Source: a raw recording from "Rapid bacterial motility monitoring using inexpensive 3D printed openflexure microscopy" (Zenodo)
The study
The authors use a low-cost 3D printed microscope with a Raspberry Pi camera for a miniature antibiotic susceptibility assay. Bacteria (about 1e8 CFU/mL) are added to the open end of 200 µm plastic microcapillaries filled with 0.4% Mueller-Hinton soft agar, with or without antibiotic.

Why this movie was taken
One inlet was filmed per condition; this is the P. aeruginosa ATCC 10145 recording without antibiotic. Cells are unstained. Top: bright field in grey. The capillary rises gently from the left; its inlet is probably at the dark band on the right (inferred). Bottom: the same field minus its median over time, band-pass filtered and amplified; anything that moves shows as dark or bright dots depending on focus, stationary objects vanish, and wall or debris outlines and field-wide grain changes come from drift or compression. The focal plane is thinner than the capillary. About 0.6-0.7 µm/pixel (inferred). 120 frames, each the mean of 2 camera frames, about 0.133 s apart: a 16 s excerpt, about 41.7-57.7 s into the file (approximate). Time since adding bacteria and temperature are unknown; no stimulus is recorded. The excerpt was not chosen for its content and may be uneventful.

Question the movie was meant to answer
Without antibiotic, is there bacterial movement near the inlet and, if so, where and of what kind?

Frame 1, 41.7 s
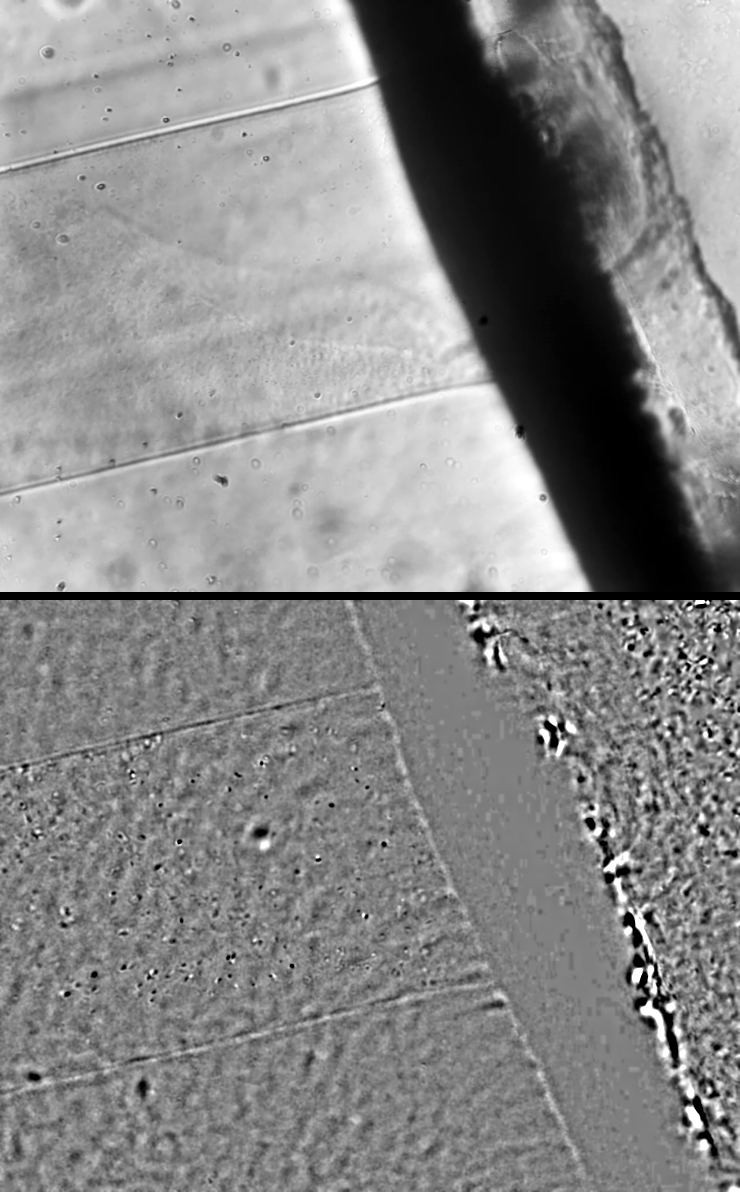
*Pseudomonas aeruginosa* is a rod about 1.5-3 µm long, usually driven by a single polar flagellum whose motor runs on ion gradients across the membrane. Reversing or pausing that motor redirects the cell. In other work the pores of 0.2% agar already average only about 0.7 µm, so cells run, reverse and spend long pauses trapped [PMC13188907]; a uniform 0.4% gel should be tighter still, and only its wider pores or liquid gaps would let a cell run far. Growing cells deplete nutrients and can spread outward by chemotaxis. This antibiotic-free control asks whether bacteria near the inlet are moving, giving a baseline against which drug-induced loss of motility or growth could be judged.

Bacteria have probably already entered the agar: the motion panel shows many compact, cell-sized dots between the capillary walls, densest away from the inlet and through the middle of the lumen, sparser in the strip against the lower wall, and almost none in the area below the capillary. That confinement argues against camera noise, and the mix of dark and bright dots fits cells at different depths. Beyond the dark band, the coarse, strong fluctuations suggest a moving, possibly crowded suspension, but flow or shifting debris at that edge could also cause them. The larger spot mid-lumen is too big for one cell, perhaps a defocused particle or clump. One frame cannot separate swimming from Brownian jiggling or drift; persistent, independently directed tracks would.

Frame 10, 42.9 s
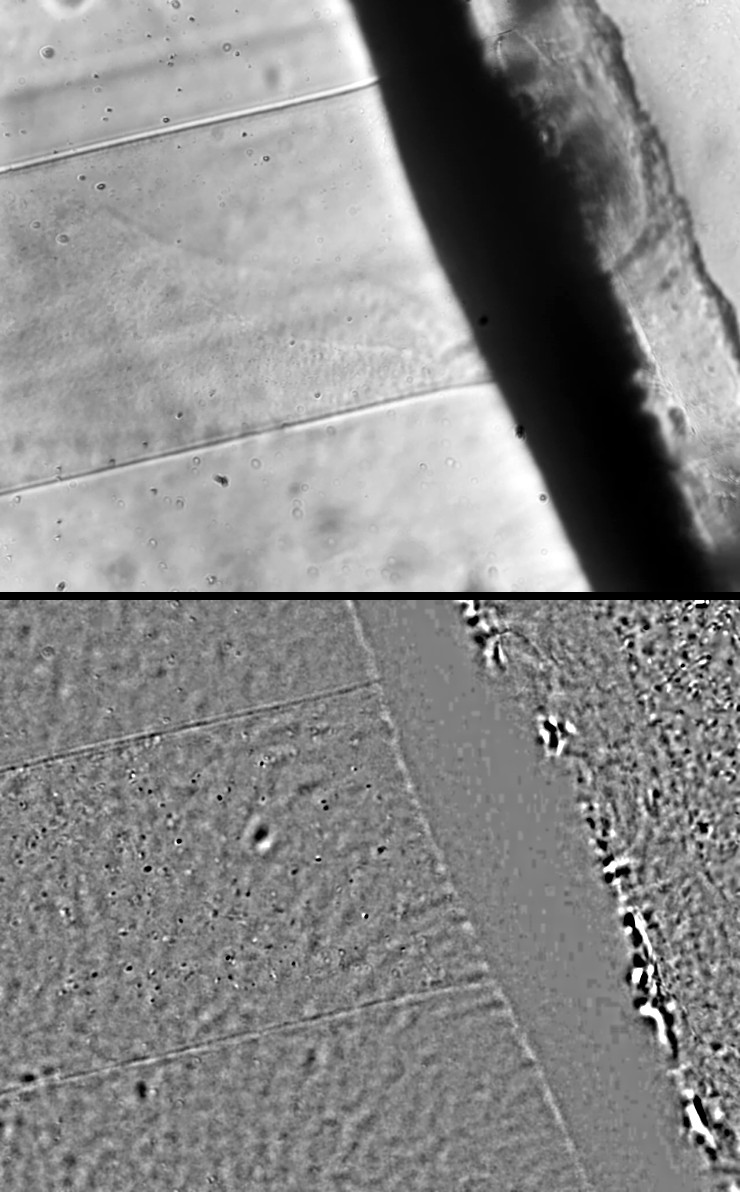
Some *P. aeruginosa* are swimming. In mid-lumen a dark, cell-sized object leaves the neighbourhood of the large spot and runs almost straight toward the lower wall, covering about 26 µm in 0.8 s, roughly 30 µm/s. Another in the upper lumen travels about 22 µm in 0.9 s, away from the dark band. A non-swimming cell would diffuse only about 1-1.5 µm in a second, so these displacements need a working flagellum; 30 µm/s is also the usual speed of this species in liquid [PMC13188907]. These runners are therefore probably in open, water-filled spaces and not squeezing through a tight mesh.

Most of the other dots, including several near the inner edge of the dark band, stay within about 3 µm. They may be trapped in pores, paused, or non-motile and jiggling. Some dots also vanish or appear, as cells do when they cross the thin focal plane.

The runs point different ways while their neighbours stay put, which rules out bulk flow in the lumen as the cause. The large mid-lumen spot barely moves, supporting a particle or clump. Beyond the dark band, the fine grain keeps changing while the bright rim stays fixed, which alone does not prove swimming there.

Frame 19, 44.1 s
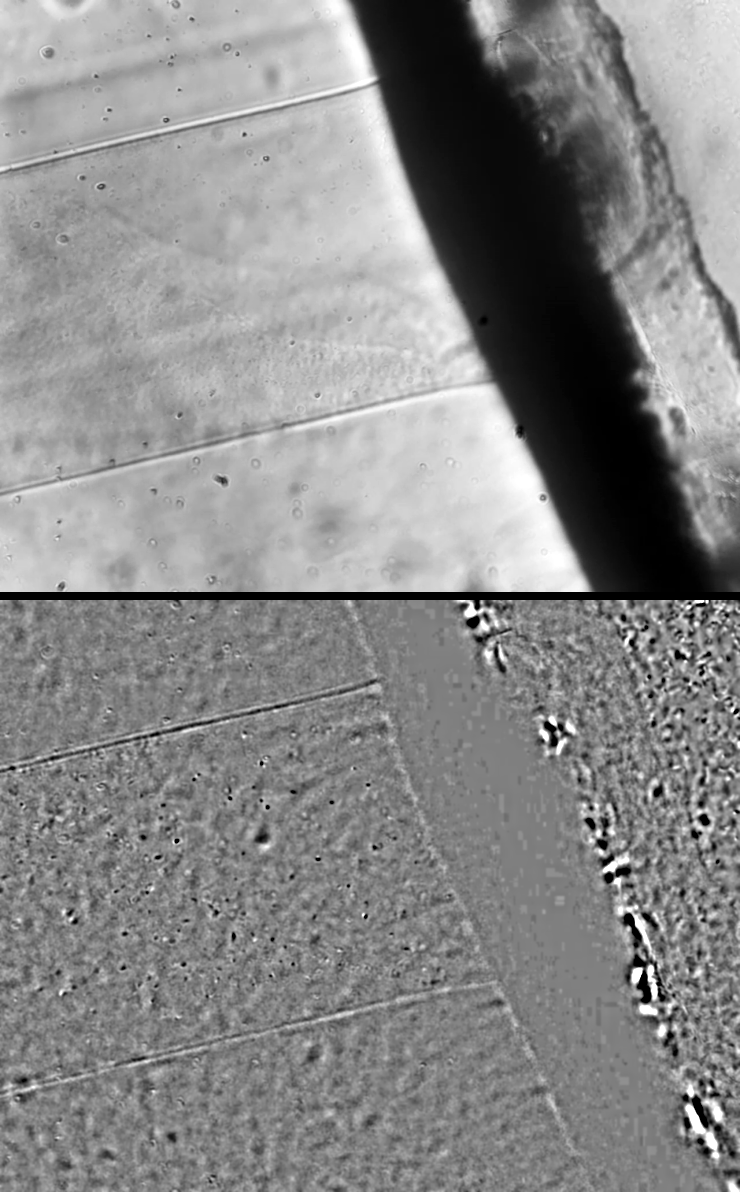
Flagellar swimming continues. The cell running toward the lower wall from mid-lumen keeps its course and crosses another 24 µm in about 0.9 s, making nearly 60 µm in little over two seconds without an obvious stop. In the upper lumen nearer the dark band, a second cell runs about 20 µm in 0.9 s, also at 20-25 µm/s. Runs this long would be unusual in uniform agar: for *P. putida* in 0.3% agar the mean run is about 5 µm [PMC12205082]. The gel here probably contains wide channels or liquid-filled gaps.

Around the runners, most dots hold within about 3 µm, among them several near the inner edge of the dark band. Trapping between hops, a resting motor or plain Brownian motion could each explain these, and because the motion panel hides anything truly fixed, the immobile share is probably underestimated.

The runners and their stationary neighbours share no common direction, so the lumen is not flowing. The large mid-lumen spot weakens almost in place, more like refocusing or a slight shift than cell behaviour. Beyond the dark band, some coarse spots persist at nearly the same sites while others change.

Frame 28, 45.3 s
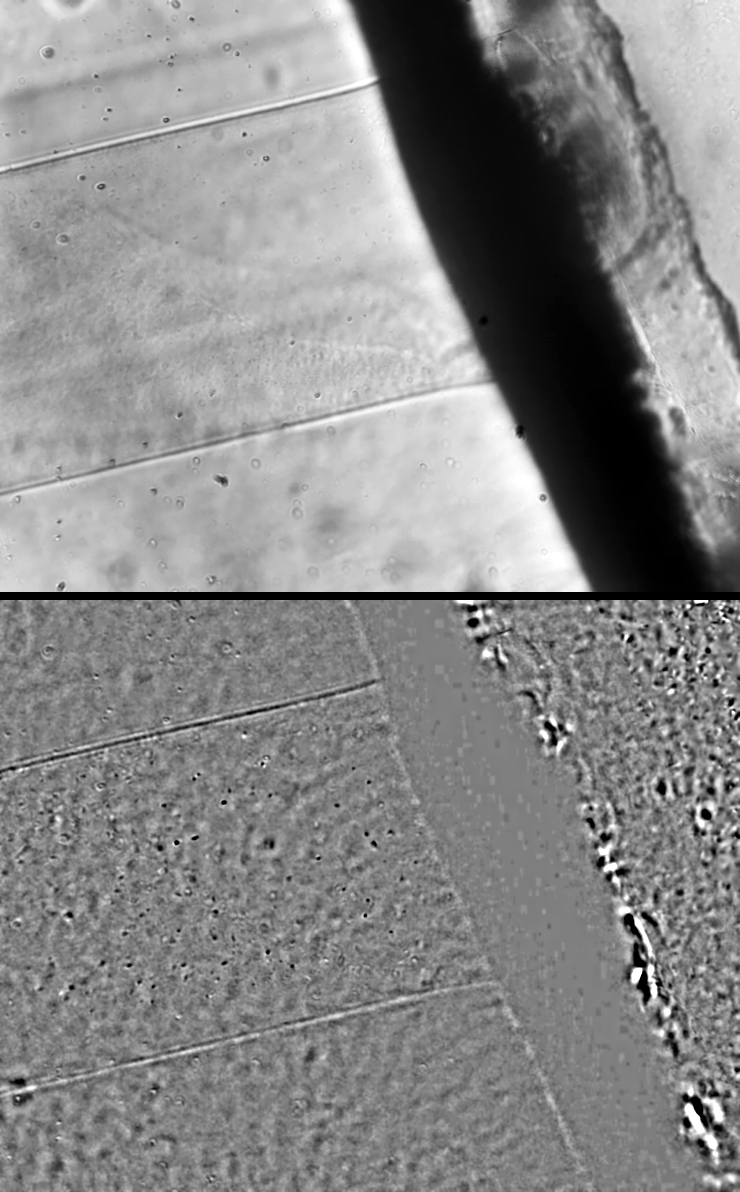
Swimming and staying put go on side by side. Deep in the lumen, one *P. aeruginosa* follows a gently curved path for about 26 µm in 1.2 s, continuing a run already under way. In the upper lumen another travels about 24 µm straight away from the dark band in 1.1 s. Both move at roughly 20 µm/s, some fifteen times farther than diffusion would carry a cell in that time, so their flagella must be turning. The curved path suggests a cell steered by a surface or by the shape of the open space, though a swimming rod also turns slowly on its own.

Near the inner edge of the dark band, the objects stay local. One dot remains within roughly 1-3 µm throughout this 1.2 s, while close neighbours shift relative to it or fade in and out. These small movements fit cells wriggling or paused in pores, but they are close enough to the Brownian scale that flagellar activity is not required.

The large mid-lumen spot stays weak, then partly regains contrast nearly in place, which still suggests a refocusing particle or clump. Beyond the dark band, the coarse spots shift slowly by a few µm at most; no rapid run is seen there.

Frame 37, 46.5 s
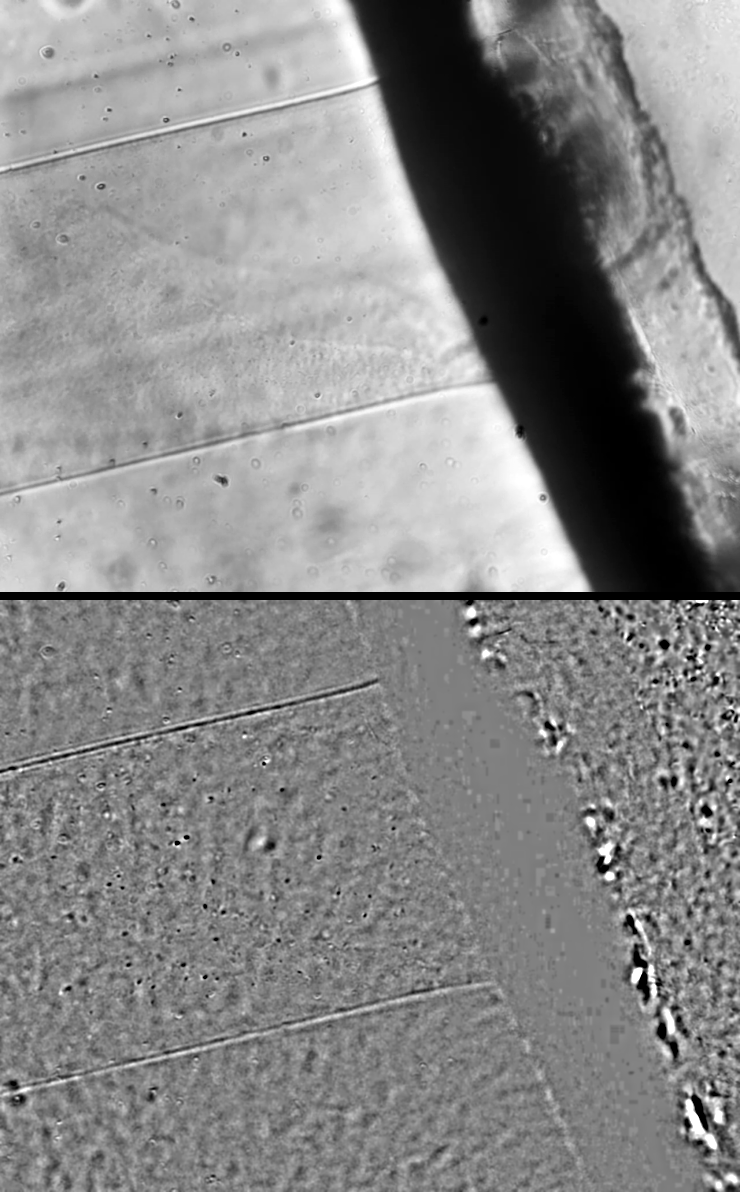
Cells keep running in the middle of the lumen while the group near the dark band thins. One *P. aeruginosa* there, climbing from the lower lumen toward the upper wall, covers about 15 µm in half a second, and another runs about 15 µm inward, away from the band, in 0.7 s. Speeds of 20-30 µm/s mean that these cells are driven by their flagella.

Just inside the dark band, the small cluster of five or so dots at 45.3 s thins over the next second until only a few faint ones remain, with no run to mark an exit. Those that last longest move only a few µm. They have probably left the thin focal plane, by swimming in depth, hopping between pores or diffusing.

Other cell-sized dots stay plentiful in mid-lumen. A close pair near the middle seems to persist with its spacing altered by a few µm, which suggests independent local motion, if these are the same two cells.

The large mid-lumen spot changes to a bright-and-dark doublet almost in place, consistent with a particle shifting slightly or refocusing. At the debris edge beyond the band, one patch changes abruptly near 46.4 s while the agar does not, so that step is local and says nothing about the cells.

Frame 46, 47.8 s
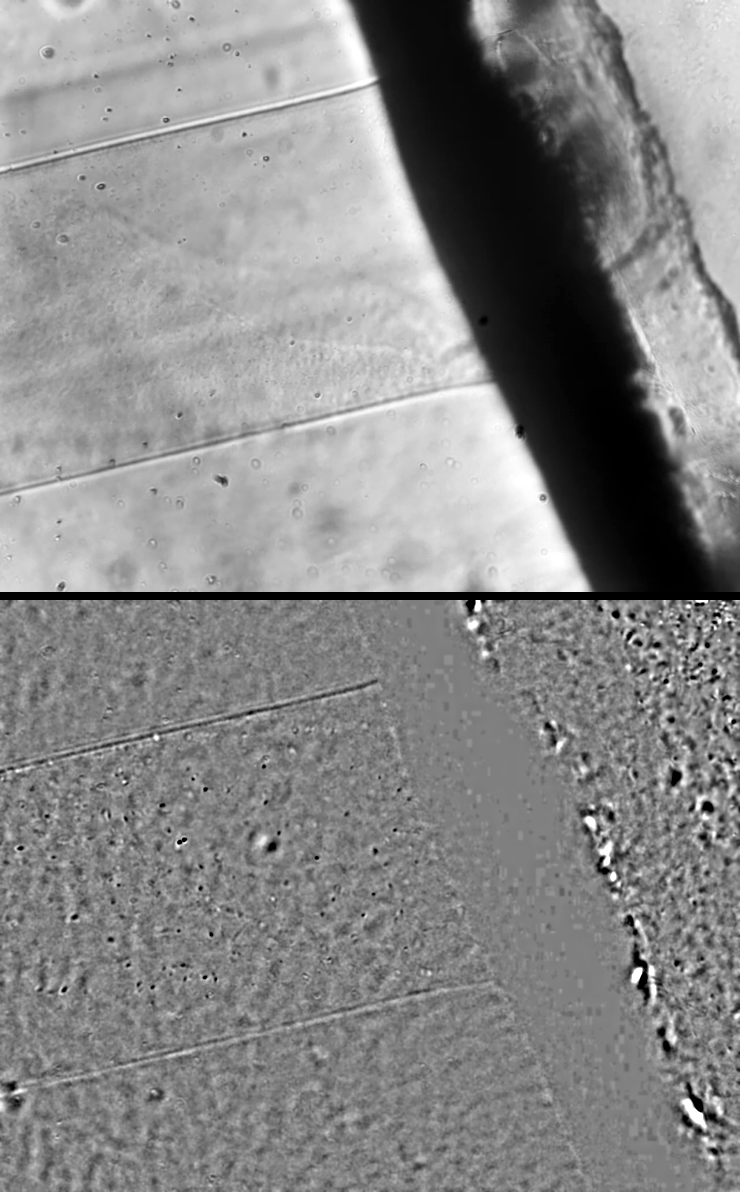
*P. aeruginosa* swim in opposite directions through the same lumen. One cell in the lower middle runs about 26 µm toward the inlet in 1.2 s, while another in the upper lumen runs about 22 µm away from it in 0.9 s, both at just over 20 µm/s. Neither flow nor stage drift could carry neighbours opposite ways, and diffusion is more than ten times too weak, so each cell is propelled by its own flagellum.

Most other dots are local. In the lower part of the lumen, a loose row of about five keeps nearly the same arrangement for the whole 1.2 s, with shifts of only a few µm. The close mid-lumen pair also remains, more tightly spaced, which fits two objects moving independently. Confinement in agar pores would explain these, and so would cells whose motors are idle and which only diffuse; the displacements do not separate the two.

Near the inner edge of the dark band, two dots hold roughly their places and another becomes distinct by 47.8 s, so the thinning there was not a lasting departure. The newcomer could have swum, hopped or drifted into focus.

Beyond the band, several coarse dark spots gain or lose contrast almost in place, without rapid swimming.

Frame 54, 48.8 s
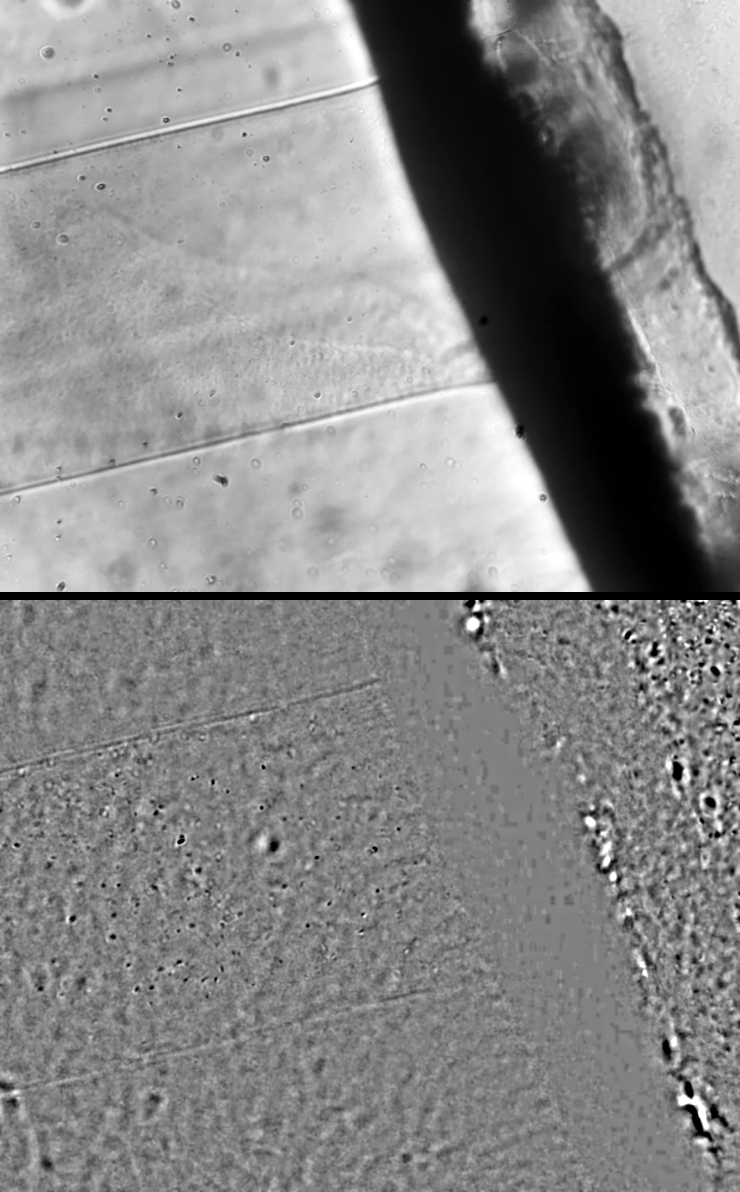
Swimming cells now cross the lower half of the lumen. One *P. aeruginosa* runs about 19 µm toward the lower wall in under a second, and the cell already heading toward the inlet covers about 18 µm more on the same course. At close to 20 µm/s both are well beyond diffusion, which would give about 1-1.5 µm.

The resident cells differ from these runners. In the lower lumen, most of the loose row is still recognisable after about two seconds, although individual spacings have changed by a few µm and one or two members have faded. Passive diffusion would give roughly 2 µm over that time, so confinement or idle motors remain enough to explain it. Near the inner edge of the dark band, at least two dots also hold their places.

The close mid-lumen pair has merged into one compact spot. Two cells overlapping in depth would look like this, and so would a joined, dividing pair turning end-on.

The large mid-lumen spot stays put. Contrast across the whole field is refreshed by the video compression near 48 s, so the ringing of spots beyond the band and part of the fading at that moment are not biological.

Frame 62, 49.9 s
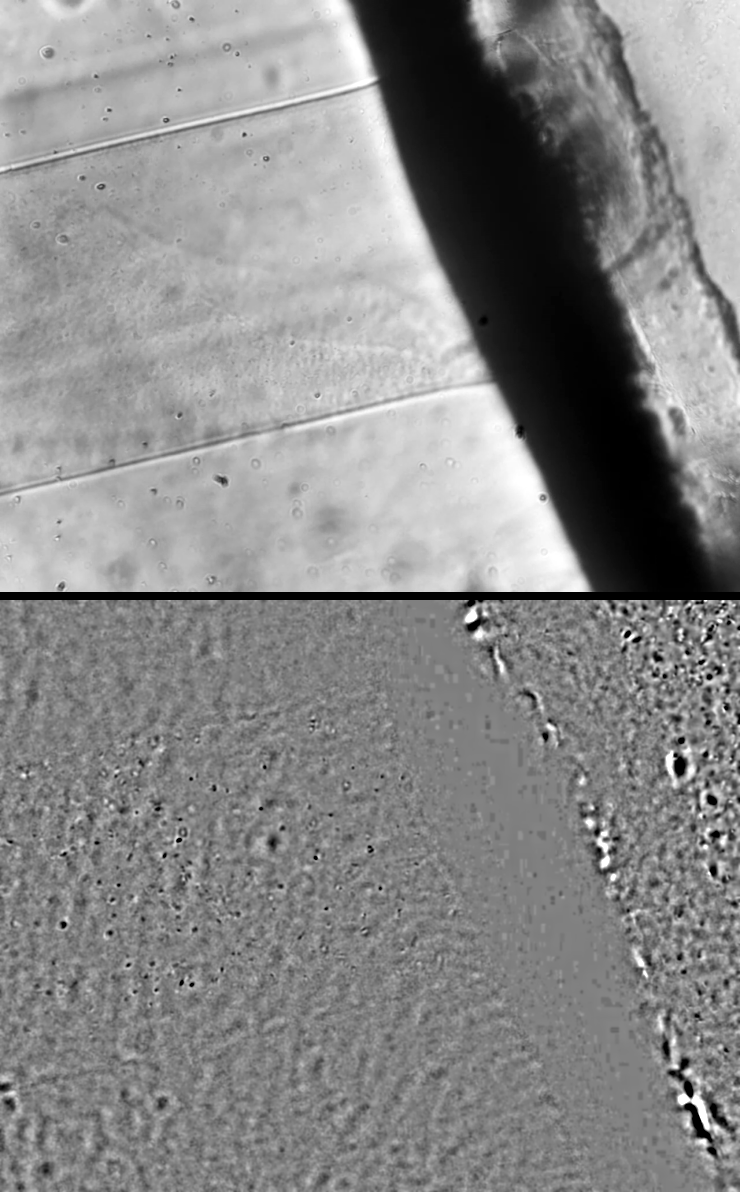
Fewer *P. aeruginosa* are in view, but at least one is still swimming: in mid-lumen a cell finishes an inward run, covering about 13 µm in 0.7 s at 20 µm/s. That is far more than diffusion allows. The smaller number of runs probably reflects fewer cells in the focal plane, because fewer dots are visible altogether, though cells pausing or a change in contrast could also contribute.

Many other dots move only locally. As the capillary wall outlines fade almost completely, the field is probably passing close to its average position, yet these dots stay distinct and largely confined to the lumen. They must therefore have changed place at some point, by trapped wriggling, hopping or Brownian motion.

Near the inner edge of the dark band, one dot holds within about 2 µm throughout. The row in the lower lumen thins, leaving a close pair and a few neighbours, which cells leaving the focal plane or losing contrast would explain.

The large mid-lumen spot fades in place along with the walls, supporting a nearly stationary particle or clump. New arcs at the debris edge appear by 49.2 s and then persist, suggesting a local shift of debris or a local compression step, not bacterial swimming.

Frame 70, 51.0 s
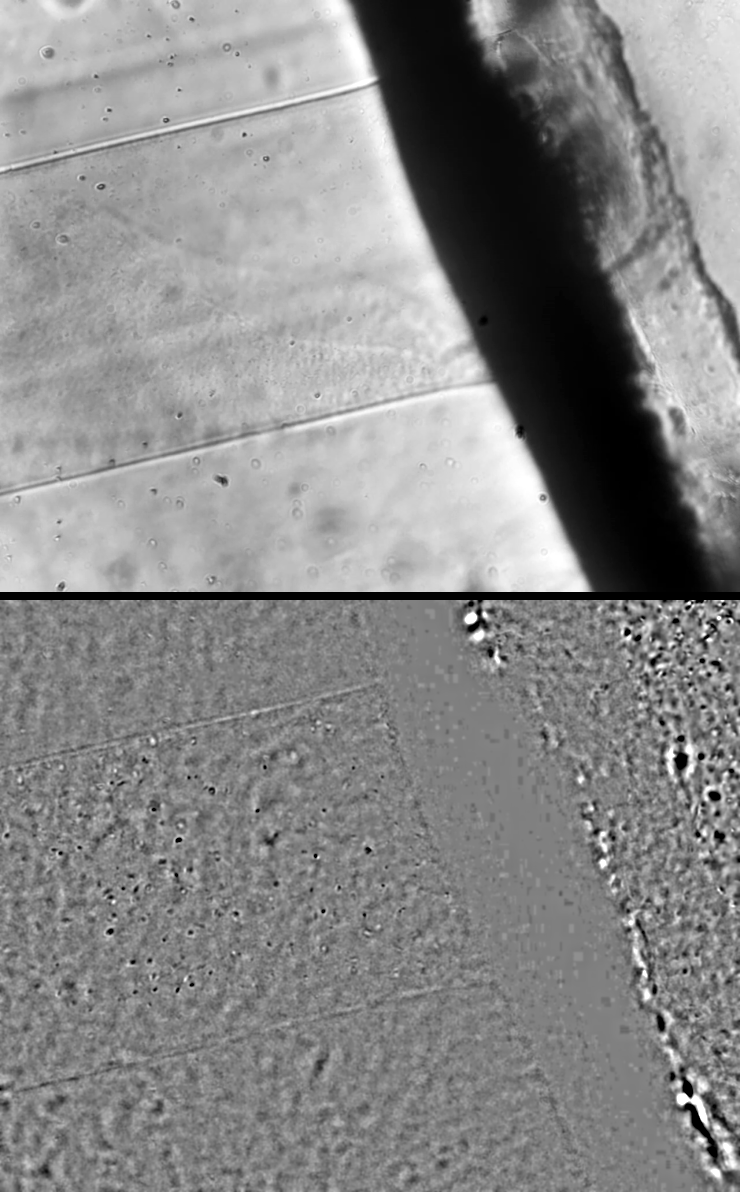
Two *P. aeruginosa* swim almost side by side through mid-lumen, each covering 27-29 µm in 1.1 s. Their course is inward, away from the inlet, and toward the lower wall. At about 25 µm/s they move close to the speed this species reaches in liquid, so their path must be largely open. They may be following the same channel or climbing the same gradient, but two cells could also share a heading by chance. Flow is unlikely, because dots close by do not move with them.

Many other cells are held locally. One dot near the inner edge of the dark band, several in mid-lumen and the close pair in the lower lumen keep their places to within about 1-3 µm for this 1.1 s, so the population is mixed: some cells run while others are trapped, paused or non-motile.

One small object nearer the lower wall and dark band alternates between dark and bright contrast within a few tenths of a second while barely moving. A cell rocking or bobbing in its pore, perhaps with its flagellum turning, would do this, but so would Brownian tumbling of a rod.

The wall outlines return, but the shift is well below the size of a cell and cannot produce these runs.

